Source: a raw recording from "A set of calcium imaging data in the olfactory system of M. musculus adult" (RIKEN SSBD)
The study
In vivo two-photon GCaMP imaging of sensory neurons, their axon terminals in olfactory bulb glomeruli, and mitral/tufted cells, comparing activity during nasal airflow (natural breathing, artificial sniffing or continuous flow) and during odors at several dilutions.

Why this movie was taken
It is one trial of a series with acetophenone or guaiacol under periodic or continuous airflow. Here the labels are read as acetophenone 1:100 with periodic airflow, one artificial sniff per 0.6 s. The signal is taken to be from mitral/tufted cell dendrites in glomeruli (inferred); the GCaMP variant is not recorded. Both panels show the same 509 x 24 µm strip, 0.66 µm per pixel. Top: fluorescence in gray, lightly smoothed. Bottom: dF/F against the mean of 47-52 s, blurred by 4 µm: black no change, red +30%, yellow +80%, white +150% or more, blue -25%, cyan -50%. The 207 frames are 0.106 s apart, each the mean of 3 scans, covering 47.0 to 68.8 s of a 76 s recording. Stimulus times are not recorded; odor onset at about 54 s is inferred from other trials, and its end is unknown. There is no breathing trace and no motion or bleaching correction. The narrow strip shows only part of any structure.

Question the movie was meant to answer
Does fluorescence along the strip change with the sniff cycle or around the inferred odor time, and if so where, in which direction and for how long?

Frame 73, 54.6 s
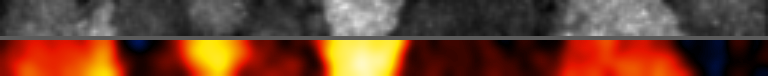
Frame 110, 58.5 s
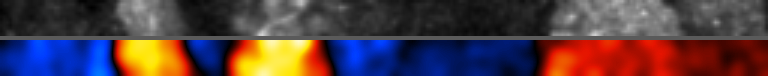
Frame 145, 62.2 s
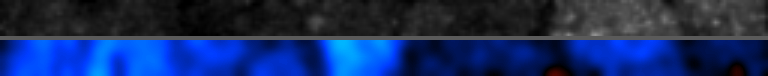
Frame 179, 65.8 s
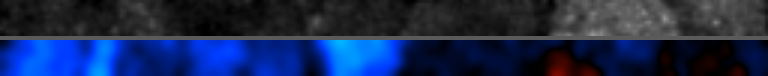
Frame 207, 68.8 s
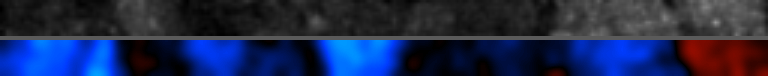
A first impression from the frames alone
A rim of the brightest glomerulus stays above baseline for about 10 s while its core falls far below. Seen: from 56.9 s to about 66.3 s a small zone at one border remains above baseline in nearly every displayed frame, including sniff troughs when the core is about 20-40% below. It stands out again as the strongest part of the post-odor peaks at 63.7-64.4 s, then fades by 66.9-67.5 s. The notes treat this glomerulus as one unit. Inference: the rim could be dendrites of different cells, for example external tufted or periglomerular, a second glomerulus overlapping at the border, or a compartment with persistent calcium or weaker inhibition. The main rival is a small focus or lateral shift, because this border also looks sharper in the raw image after the odor and a shift gives a false gain at an edge.

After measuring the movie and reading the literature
A slow, cell-sized patch at a glomerulus's edge
At one edge of a bright smell-processing unit in one mouse brain, a patch about the size of a cell loses its calcium signal about four times more slowly than the rest of the unit after acetophenone under steady airflow, and with sniff-like airflow it stays mostly lit between sniffs; what the patch is and why it is slow are untested.

What cannot be tested comes first: there is no z-stack, wider field or label, so what the patch is stays inferred. The one mechanism test that could be run went against the simplest version of the explanation.

The first reader saw a rim of the brightest glomerulus stay above baseline while its core fell. What is there is smaller than a rim. In file 20 the core follows each sniff, swinging between about +0.84 and -0.35 during the odor, with a sniff average above baseline (+0.24). The displayed frames mostly caught low phases. The left border has shallower troughs, and the effect is concentrated in a spot at x548-562, bottom rows, above zero in 94% of frames 94-189 against 45% for the core. It ranks first of 20 patches of this glomerulus in both periodic acetophenone trials.

Continuous airflow removes the sniff problem. After acetophenone the core decays in 0.27-0.28 s and the spot in 1.06-1.17 s. It is the only one of 42 and of 43 responding patches slower than 0.8 s. The slow patch is about 8 µm wide and cut by the strip's edge.

Could processing have made it? Three-scan averaging, blur and a fixed baseline cannot make one patch slower than its neighbours. The narrow strip does cut the patch, and frame excerpting exaggerated the core's fall. Uncorrected motion of up to 0.9 px can add a false gain at this edge: correction removes about a quarter of the post-odor mean in file 20 and turns its trough slightly negative, but the decay time does not change and the opposite border shows no loss. Focus change is not excluded.

Guaiacol is a partial control. The post-odor excess over the core is absent in 2 of 2 trials (+0.26 and +0.20 in file 23), but the spot is still above zero in 95-97% of frames, because the core rises too. During guaiacol another strip just outside the border responds, and with continuous airflow a bright process stands out here. So several structures meet at this border.

The mechanism is unsettled. Slowing the core's drive to 1.1 s fits continuous trials (R2 0.95-0.96) but not periodic ones (0.49, 0.63), where the spot stays about 0.4 above prediction and a component of some 6 s, the grid edge, is needed. Slow clearance alone is therefore insufficient; persistent activity or weaker inhibition may contribute.

The reading I keep, at 0.62, is a separate slow structure, possibly a border cell's body. The nearest opened paper, PMC6597857, shows that sister cells of one glomerulus differ in duration, and PMC3578271 places responding cells within 20 µm of the border. What remains new is the contrast in one patch of one glomerulus, seen in four of four acetophenone trials. The source paper was not found.

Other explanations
1. Same tuft, but a subregion with persistent activity or weaker post-odor inhibition. For: slow clearance alone fails in periodic trials; the core undershoots more (plateau -0.64/-0.65 against -0.44/-0.51). Against: small, sharply bounded patch. 0.20.
2. Overlap with another glomerulus. For: a guaiacol-responsive zone adjoins the border. Against: that zone peaks at x536-545 and is below baseline after acetophenone (-0.13), so it is not the spot. A third, acetophenone-tuned unit remains possible. 0.08.
3. Lateral shift or focus change as sole cause. For: steep edge, shift up to 0.9 px, and correction takes about a quarter of the post-odor mean and turns the file 20 trough slightly negative. Against: no mirror loss at the other border, decay time unchanged by any shift, none in guaiacol. 0.07. Small z motion cannot be excluded.
4. Dilution by steady fluorescence (process, detector offset). For: explains the muted swings of the border's top (odor +0.38, plateau -0.14). Against: the spot's odor gain is as large as the core's and its decay is slower. 0.03 for the spot.
5. Bleaching or drift. Against: specific in place and odor. Under 0.02.

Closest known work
Nearest: PMC6597857 (eNeuro 2019, passages opened): with artificial inhalation, sister tufted cells of one glomerulus differ in latency and duration from each other and the neuropil; somata visible around the glomerulus. Same: timing diversity within a glomerulus. Differs: inhalation averages at 0.25 Hz of identified cells; decay after odor end not the subject of the passages read.
PMC3578271 (Homma 2013, passages opened): about 80% of responding juxtaglomerular cells lie within 20 µm of the matching glomerulus's border. Same: border cells responding with the glomerulus. Differs: cells identified as bodies; no border-patch against core decay seen.
PMC6397951 (2019, passages opened): juxtaglomerular calcium transients decline at various rates. Differs: no spatial contrast within a glomerulus seen.
PMC5890244 (passages opened): sister mitral/tufted cells have diverse temporal responses; spikes, not imaging.
PMC8059884 (abstract only; text search gave no match): diverse glutamate dynamics onto mitral/tufted dendrites.
Left as new: only the measured contrast in one field, about 1.1 s against 0.27 s, and its several-second excess over the core after acetophenone but not guaiacol.

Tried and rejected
Slow clearance of the core's drive at tau 1.1 s: rejected as full explanation of periodic trials (R2 0.49, 0.63; residual +0.4), near-adequate in continuous trials (R2 0.96, 0.95), best slow tau at the grid edge of 6 s in periodic trials, so not well determined. 'Above zero' as an odor-specific marker: rejected, true after guaiacol too. Sub-pixel registration (a check failed on a library option). Imposed x and y shifts with the opposite border as control. Mixing models of the rim: neighbour term helps only in guaiacol trials (R2 0.82-0.84 to 0.94), slow term in acetophenone (0.87-0.94 to 0.93-0.99). File 17's core registration after odor gave about 7 px with correlation about 0.5, while right-hand puncta moved under 1 px; treated as unreliable because the core goes dark, though that is a judgement. Whole-rim and 'core far below for 10 s' wordings rejected.

